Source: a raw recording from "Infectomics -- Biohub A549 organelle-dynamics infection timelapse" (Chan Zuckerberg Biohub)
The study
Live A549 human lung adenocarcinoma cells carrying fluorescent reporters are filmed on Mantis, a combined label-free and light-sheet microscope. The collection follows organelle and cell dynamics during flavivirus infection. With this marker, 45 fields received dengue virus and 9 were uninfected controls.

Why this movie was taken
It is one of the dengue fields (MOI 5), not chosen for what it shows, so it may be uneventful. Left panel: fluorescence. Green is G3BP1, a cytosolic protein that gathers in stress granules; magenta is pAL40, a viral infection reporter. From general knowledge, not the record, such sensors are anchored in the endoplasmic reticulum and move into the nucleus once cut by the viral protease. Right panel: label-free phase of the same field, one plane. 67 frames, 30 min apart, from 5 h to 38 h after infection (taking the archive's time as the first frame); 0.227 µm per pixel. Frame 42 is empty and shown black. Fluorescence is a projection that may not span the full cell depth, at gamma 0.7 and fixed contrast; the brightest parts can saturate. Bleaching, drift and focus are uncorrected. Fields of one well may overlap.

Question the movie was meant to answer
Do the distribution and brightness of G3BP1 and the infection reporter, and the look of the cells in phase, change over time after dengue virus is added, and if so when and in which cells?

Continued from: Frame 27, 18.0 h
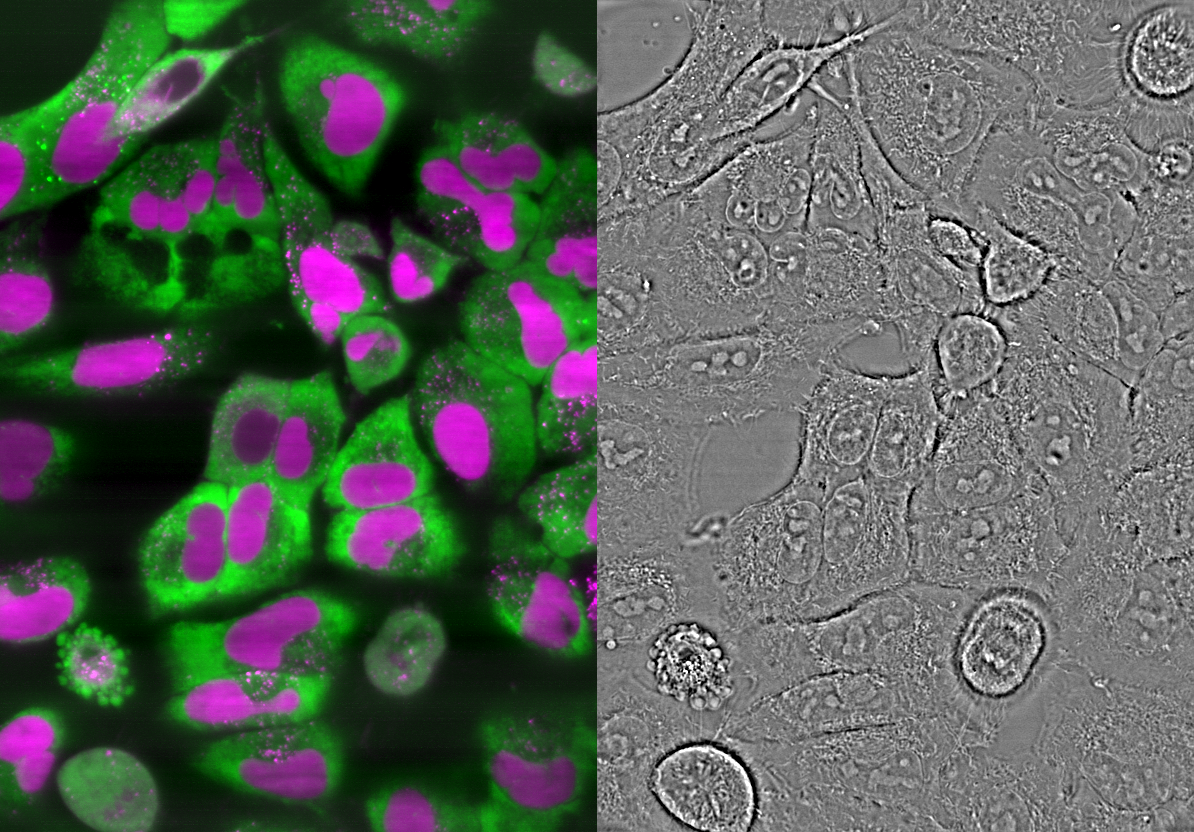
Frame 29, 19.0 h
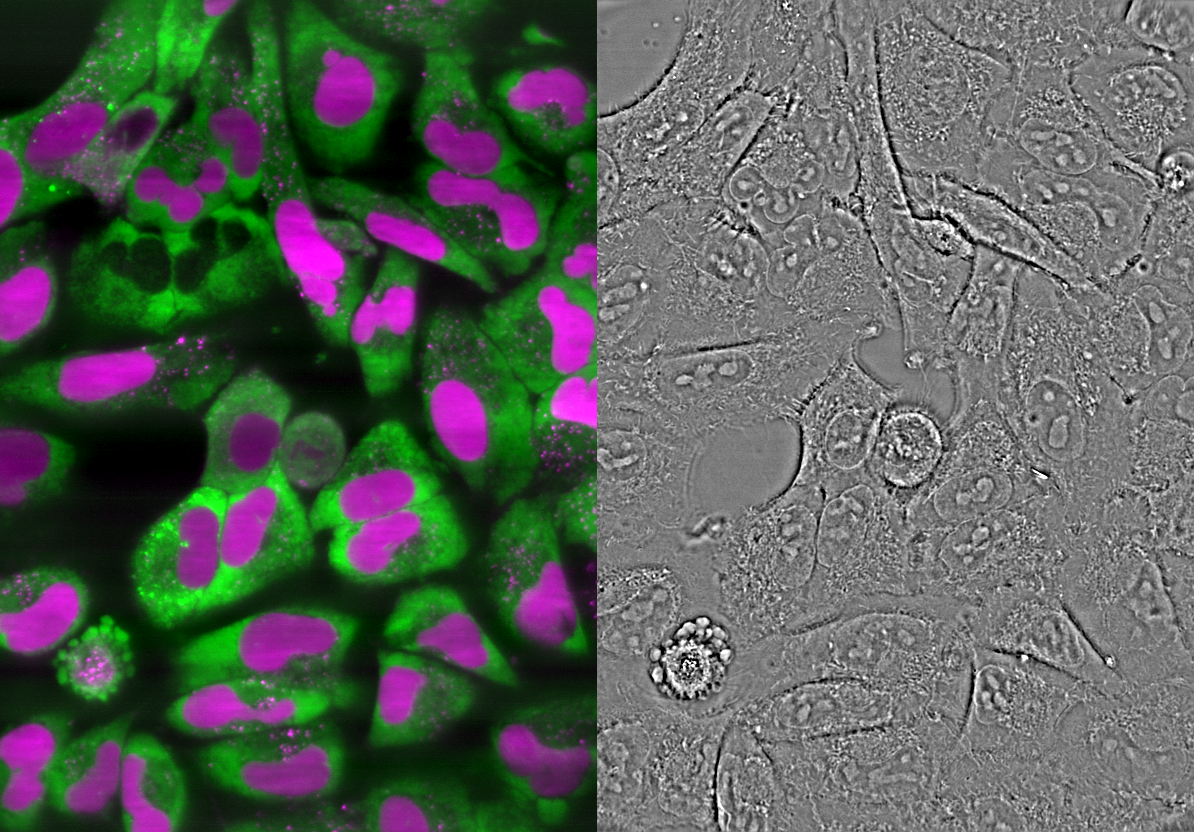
The mitotic burst finishes without arrest, and another infected cell enters mitosis. All three cells rounded at 18 h had divided by 18.5 h; their visible daughters flatten and regain bright pAL40 nuclei by 19 h, fitting re-import of a mobile pool inherited from the mother. The right-hand upper island cell, whose nucleus was moderately filled, is now rounded with its reporter scattered, so its nuclear dimming is not lost infection. Its left neighbour's nucleus is still dim, perhaps just starting to fill, while the cytoplasmic-reporter cell in the upper group remains uncleaved.

Of the lobed daughters above the dim pair, the right one's nucleus has smoothed into one body and the left one's is still lobed, so any lasting segregation error may affect only one.

G3BP1 spots thin out in the large upper cell, while small ones appear along the outer edge of the lower-left island cell. These could be a second granule response, but one time point is weak evidence. The dim pair's nuclei stay dark.

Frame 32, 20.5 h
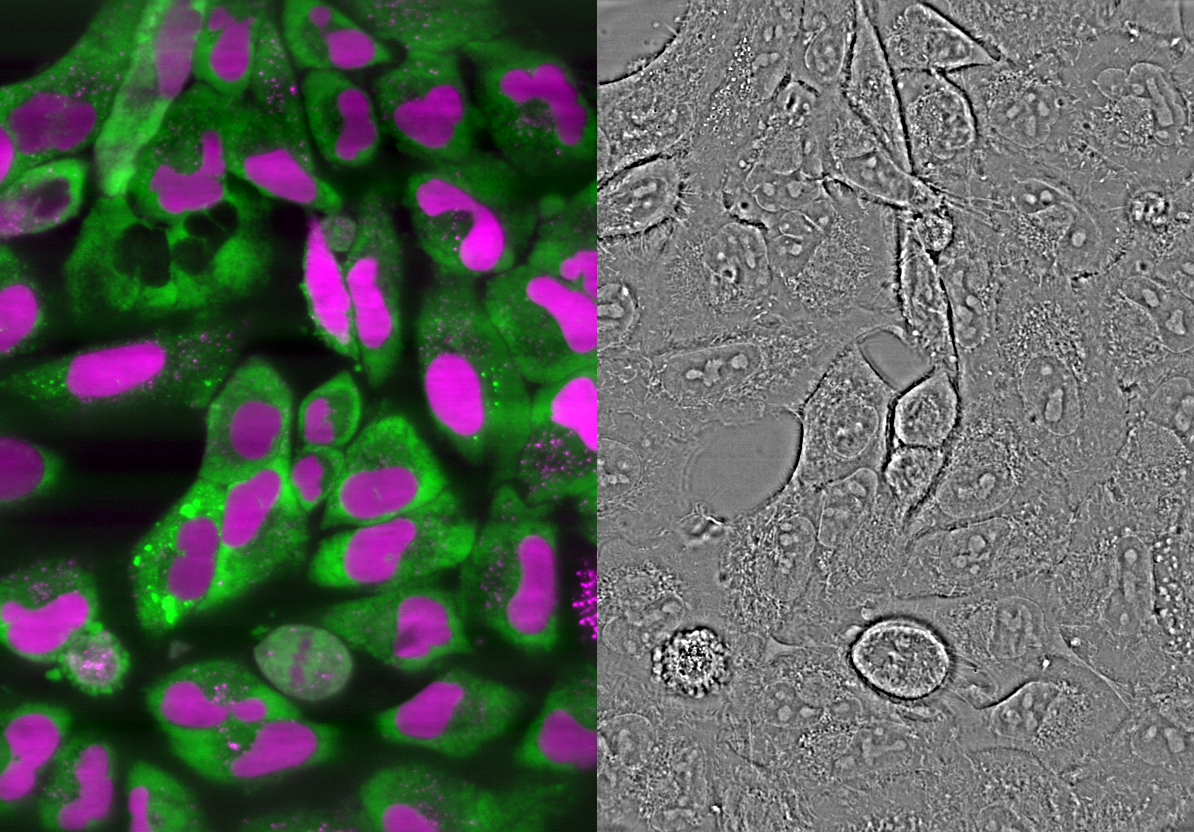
A sustained G3BP1 granule response is now established in the lower-left island cell. The small spots that I called weak evidence at 19 h enlarge and brighten at each time point into coarse bodies along its outer side, probably stress granules growing by fusion and recruitment as translation stalls. By 20.5 h, small G3BP1 spots also appear in two cells with bright nuclei, right of the gap and left of it, while most infected cells stay smooth. The response therefore seems to follow infection in individual cells, not all at once.

At the top, the narrow elongated cell's nucleus dims as pAL40 floods its cytoplasm at 20.5 h without rounding, resembling the spindle cell's presumed envelope rupture. The upper-left island cell loses cytoplasmic reporter as its nucleus fills, supporting the onset of cleavage I suspected. The upper-group cytoplasmic-reporter cell and the dim pair still have dark nuclei.

The rounded island cell divides by 19.5 h. A large upper cell rounds at 19.5 h and divides by 20 h, while one below the island reaches metaphase at 20.5 h.

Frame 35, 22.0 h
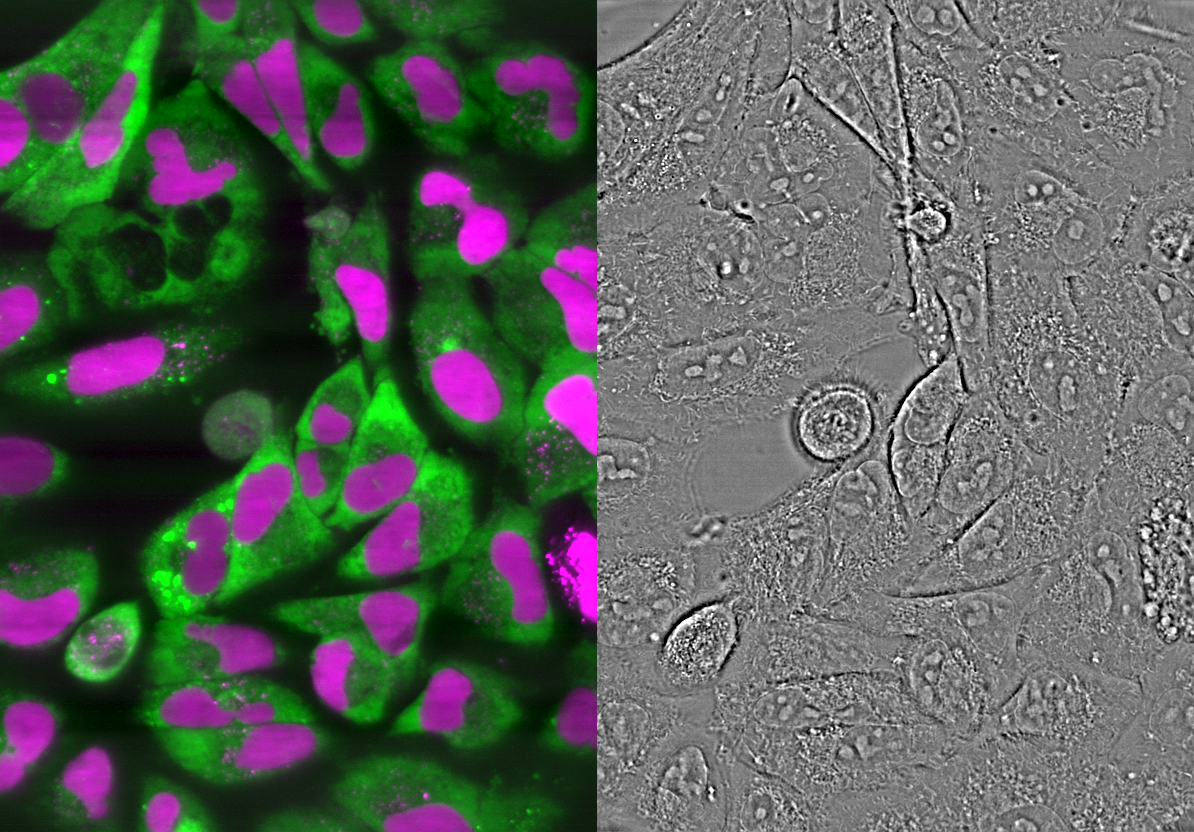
Granule-forming cells now gather their G3BP1 condensates into fewer, larger bodies. In the lower-left island cell the bodies stay coarse. The small spots in the infected cell right of the gap give way to one juxtanuclear cluster by 21.5 h, and the cell left of the gap goes from a trail of spots at 21 h to mainly one compact body beside its nucleus at 22 h. This fits granule fusion, perhaps with transport toward the nucleus, while translation stays blocked, though partial dissolution would also lower the number. Most infected cells remain smooth.

The elongated top cell refills its nucleus and clears pAL40 from its cytoplasm by 21 h, without rounding or dividing. Such quick recovery supports transient envelope rupture and repair. The former spindle cell squeezes back to the upper group with its nucleus still bright, so thinning alone does not always cause leakage; its retracting rear probably leaves the ragged G3BP1 fragment behind.

Below the island, the metaphase cell divides by 21 h and its daughters refill. The upper-left island cell is rounded with scattered reporter at 22 h, probably entering mitosis. The dim pair's nuclei stay dark, and the granular cell smooths again.

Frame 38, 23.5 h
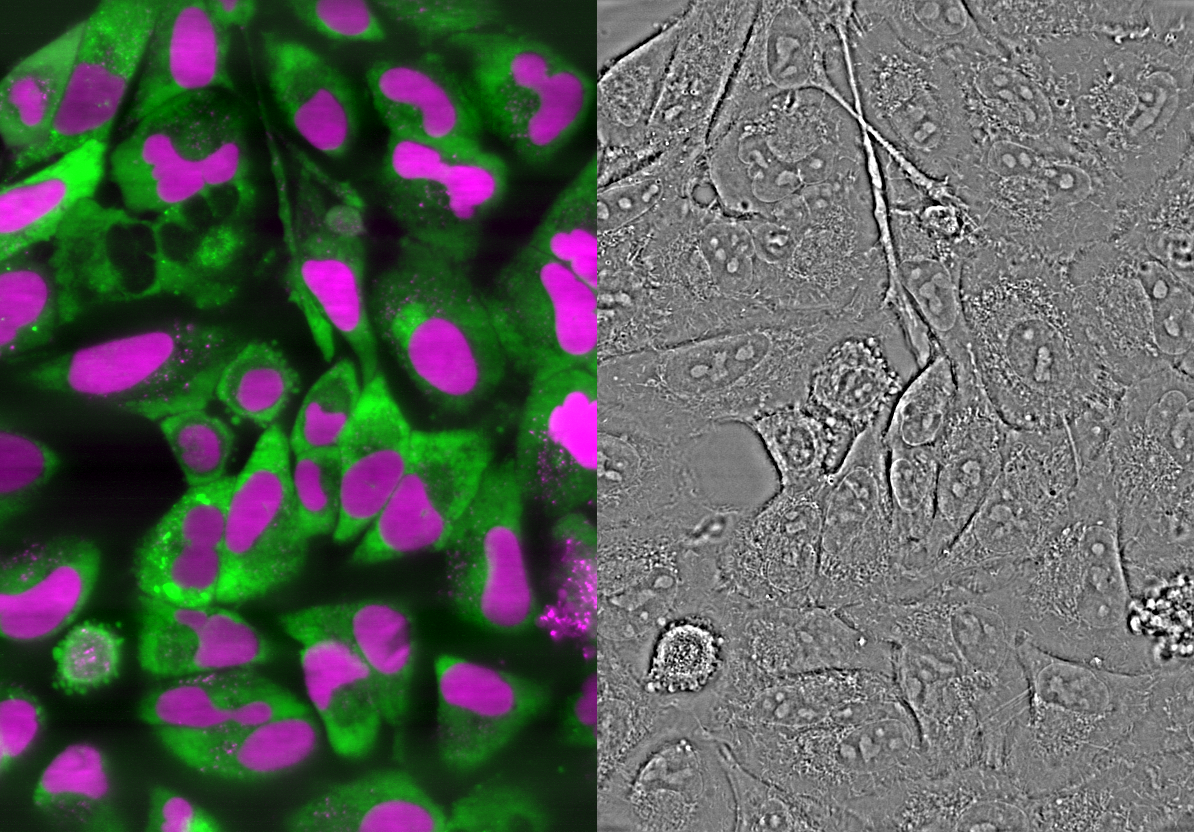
The granule response is proving uneven and partly reversible. The lower-left island cell keeps coarse G3BP1 bodies, although fewer remain by 23.5 h. The compact cluster right of the gap loosens into a diffuse juxtanuclear patch, and the left-hand cell's body fades. Translation may be recovering there, or the patch may simply be thicker cytoplasm.

The rounded upper-left island cell divides by 22.5 h. Its blebbing daughters flatten and refill their nuclei, the upper one faster.

At the right edge, a vacuole-packed cell with an intensely pAL40-filled nucleus, bright clumps and almost no cytosolic G3BP1 collapses between 23 and 23.5 h: the filled nucleus vanishes and the cell becomes a refractile, fragmented cluster. It is probably dying, and its nucleus suggests it was infected, although infection is not proven as the cause.

The ragged G3BP1 fragment is joined to the top of the field by a long thin process, along the path the former spindle cell took as it withdrew, so it is probably that cell's stretched trailing end. A second process leads to a separate, paler rounded body that has lain there since about 17.5 h. The dim pair's nuclei stay dark.

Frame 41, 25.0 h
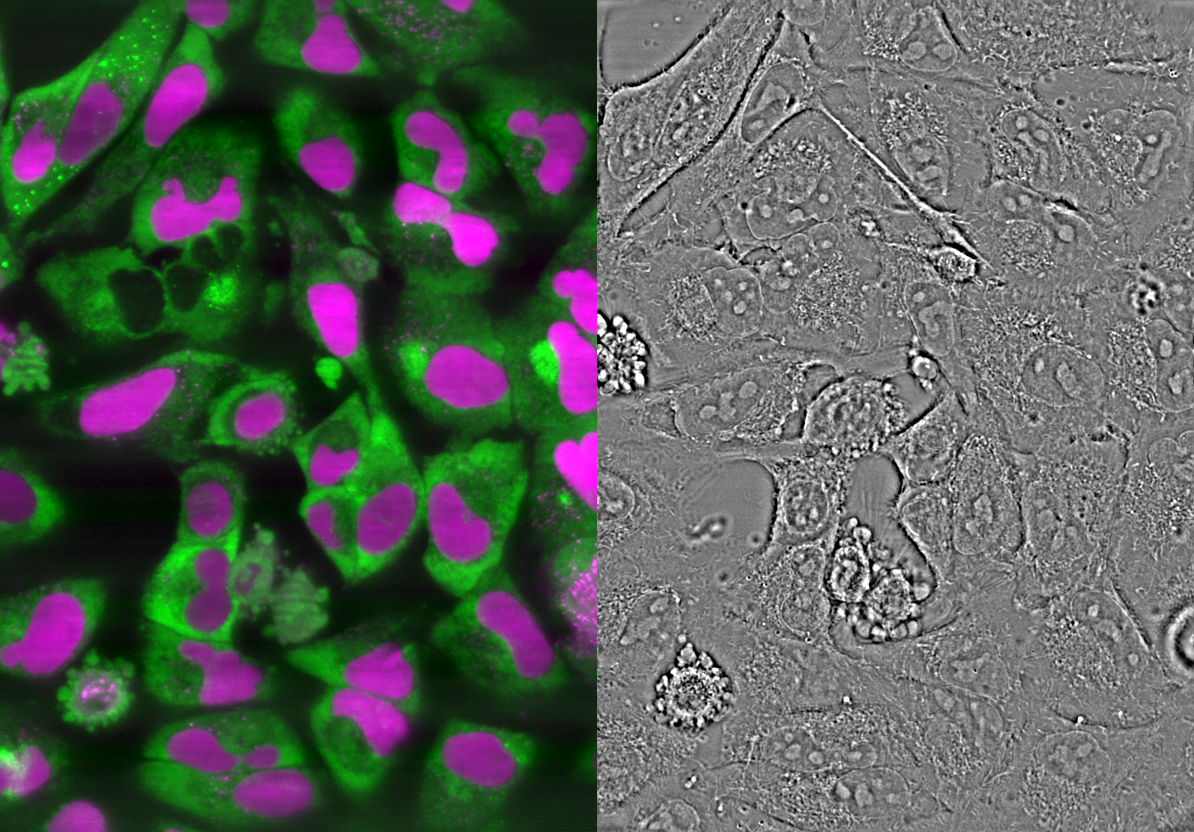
G3BP1 condensates prove reversible even where they had become coarsest. The lower-left island cell loses its bodies between 23.5 and 24 h, and G3BP1 stays spread through its cytoplasm to 25 h. Its pAL40 nucleus remains filled, so mitosis did not dissolve them. mRNA has probably been released back to translation, or viral proteins have disrupted the granules; in other work, dengue NS4B recruits the ATPase VCP, which limits stress granules (PMC8857493). Meanwhile, scattered G3BP1 spots multiply in the upper left cell with a moderately filled nucleus, probably a new granule response.

The adjoining island cell rounds by 24.5 h, scattering pAL40 except for a faint central remnant, and is two blebbing daughters by 25 h. The dim pair's nuclei stay dark.

At the right edge, the collapsed cell's refractile cluster smooths into one round body by 24.5 h and lies at the field border at 25 h, consistent with a dead cell swelling and detaching. The former spindle cell's long trailing process breaks by 24.5 h, and its stranded tip rounds into a G3BP1-rich fragment.

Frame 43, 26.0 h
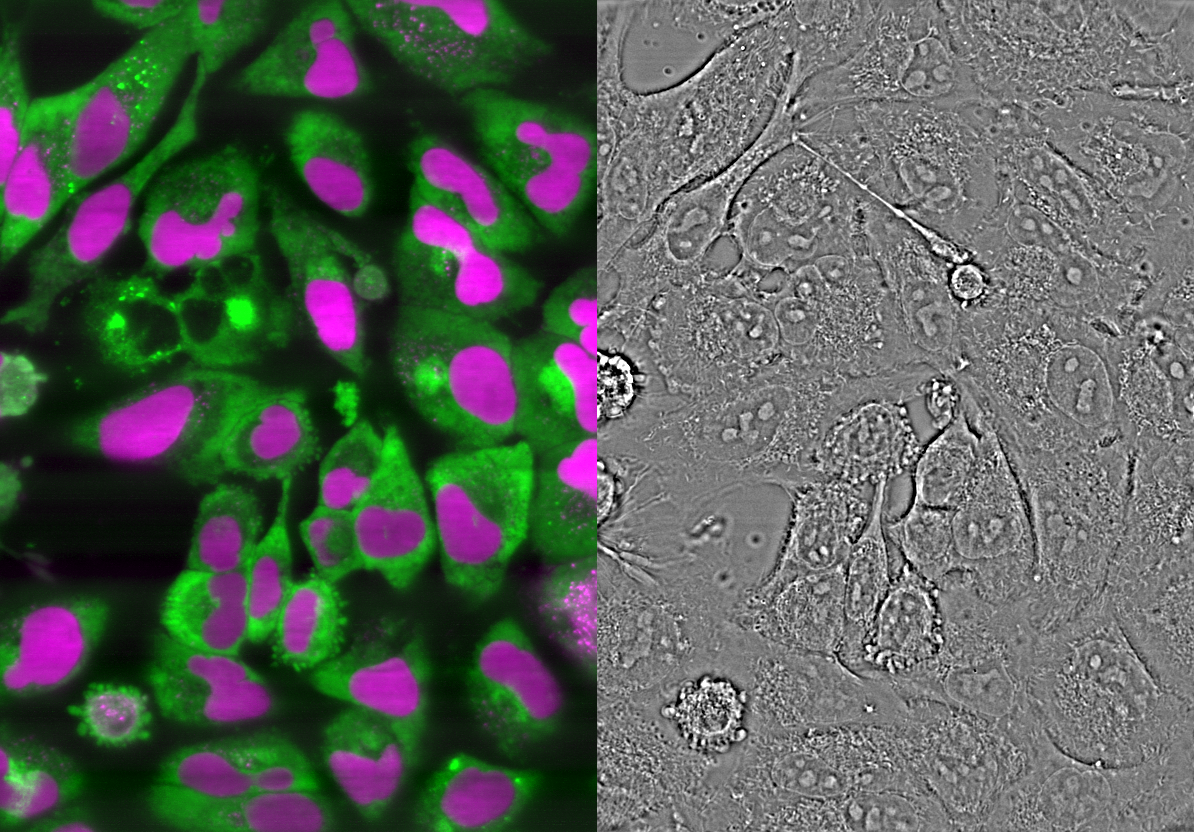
The dim sister pair now mounts a strong G3BP1 granule response, although its nuclei still lack pAL40. The right sister's fine juxtanuclear puncta at 25 h have condensed into one intense body by 26 h. The left sister, nearly smooth before, now has a compact body and smaller granules around its nucleus. Fusion and recruitment probably build these stress granules as translation stalls. Both sisters may be infected but carry too little reporter to show it, perhaps from a mother already infected at 13 h, or another stress may be acting. Granules alone therefore cannot settle infection status.

In the upper-left cell, scattered granules become coarser, and new G3BP1 bodies appear at the upper edge of a bright-nucleus cell at the lower right, while many infected cells remain smooth.

The island's blebbing daughters spread and refill their nuclei. At the left edge, a cell rounds up on radiating retraction fibres, probably entering mitosis. Just above it, a cell that was a cluster of blebs at 25 h is now a shrunken refractile body with reporter and G3BP1 mixed, probably dying.

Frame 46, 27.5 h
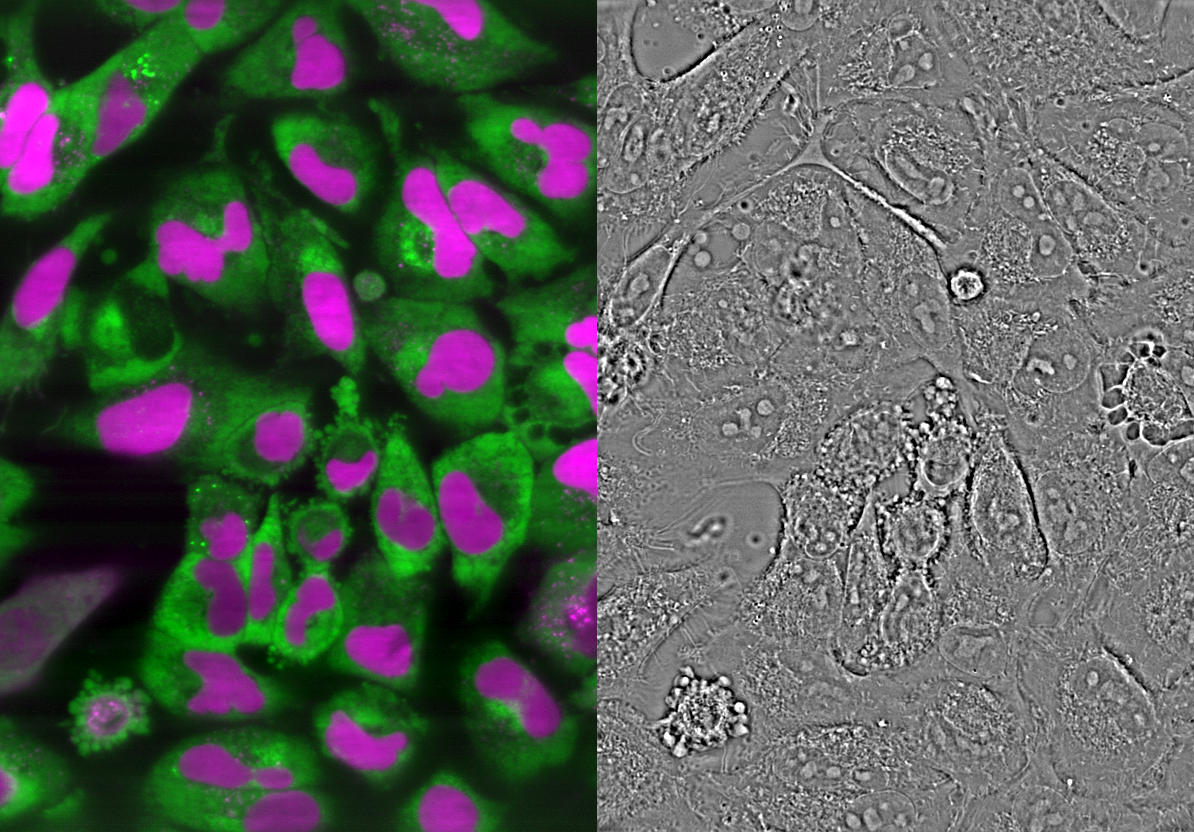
The dim sister pair ends its granule response in two ways, and one sister probably dies. Both keep bright G3BP1 bodies at 26.5 h. By 27 h the right sister has lost its body and shrunk into a ragged, refractile cell, and by 27.5 h its G3BP1 is almost gone over phase debris, as if the membrane had ruptured. The left sister survives with mostly diffuse, patchy juxtanuclear G3BP1. Infection remains unproven, since neither nucleus ever filled with pAL40.

Granules elsewhere also turn over. The lower-right cell's bodies dissolve by 27 h, the upper-left cell keeps its cluster, an upper-right infected cell gains juxtanuclear spots, and the upper-left island cell shows new puncta.

At the lower left, a bright nucleus dims abruptly at 27.5 h while pAL40 spreads through an elongated, unrounded cell; envelope rupture or breakdown at the start of mitosis would both look like this. Several island nuclei, some already curved by 25 h, are crescents around rounded, G3BP1-poor zones, perhaps remodelled ER or vacuoles. In other work, flaviviruses including dengue gather ER and replication sites into a perinuclear compartment (PMC10754076), and in A549 cells infected with Zika or West Nile virus the sites cluster on one side of the nucleus (PMC13288479). The granular cell flattens, then blebs again.

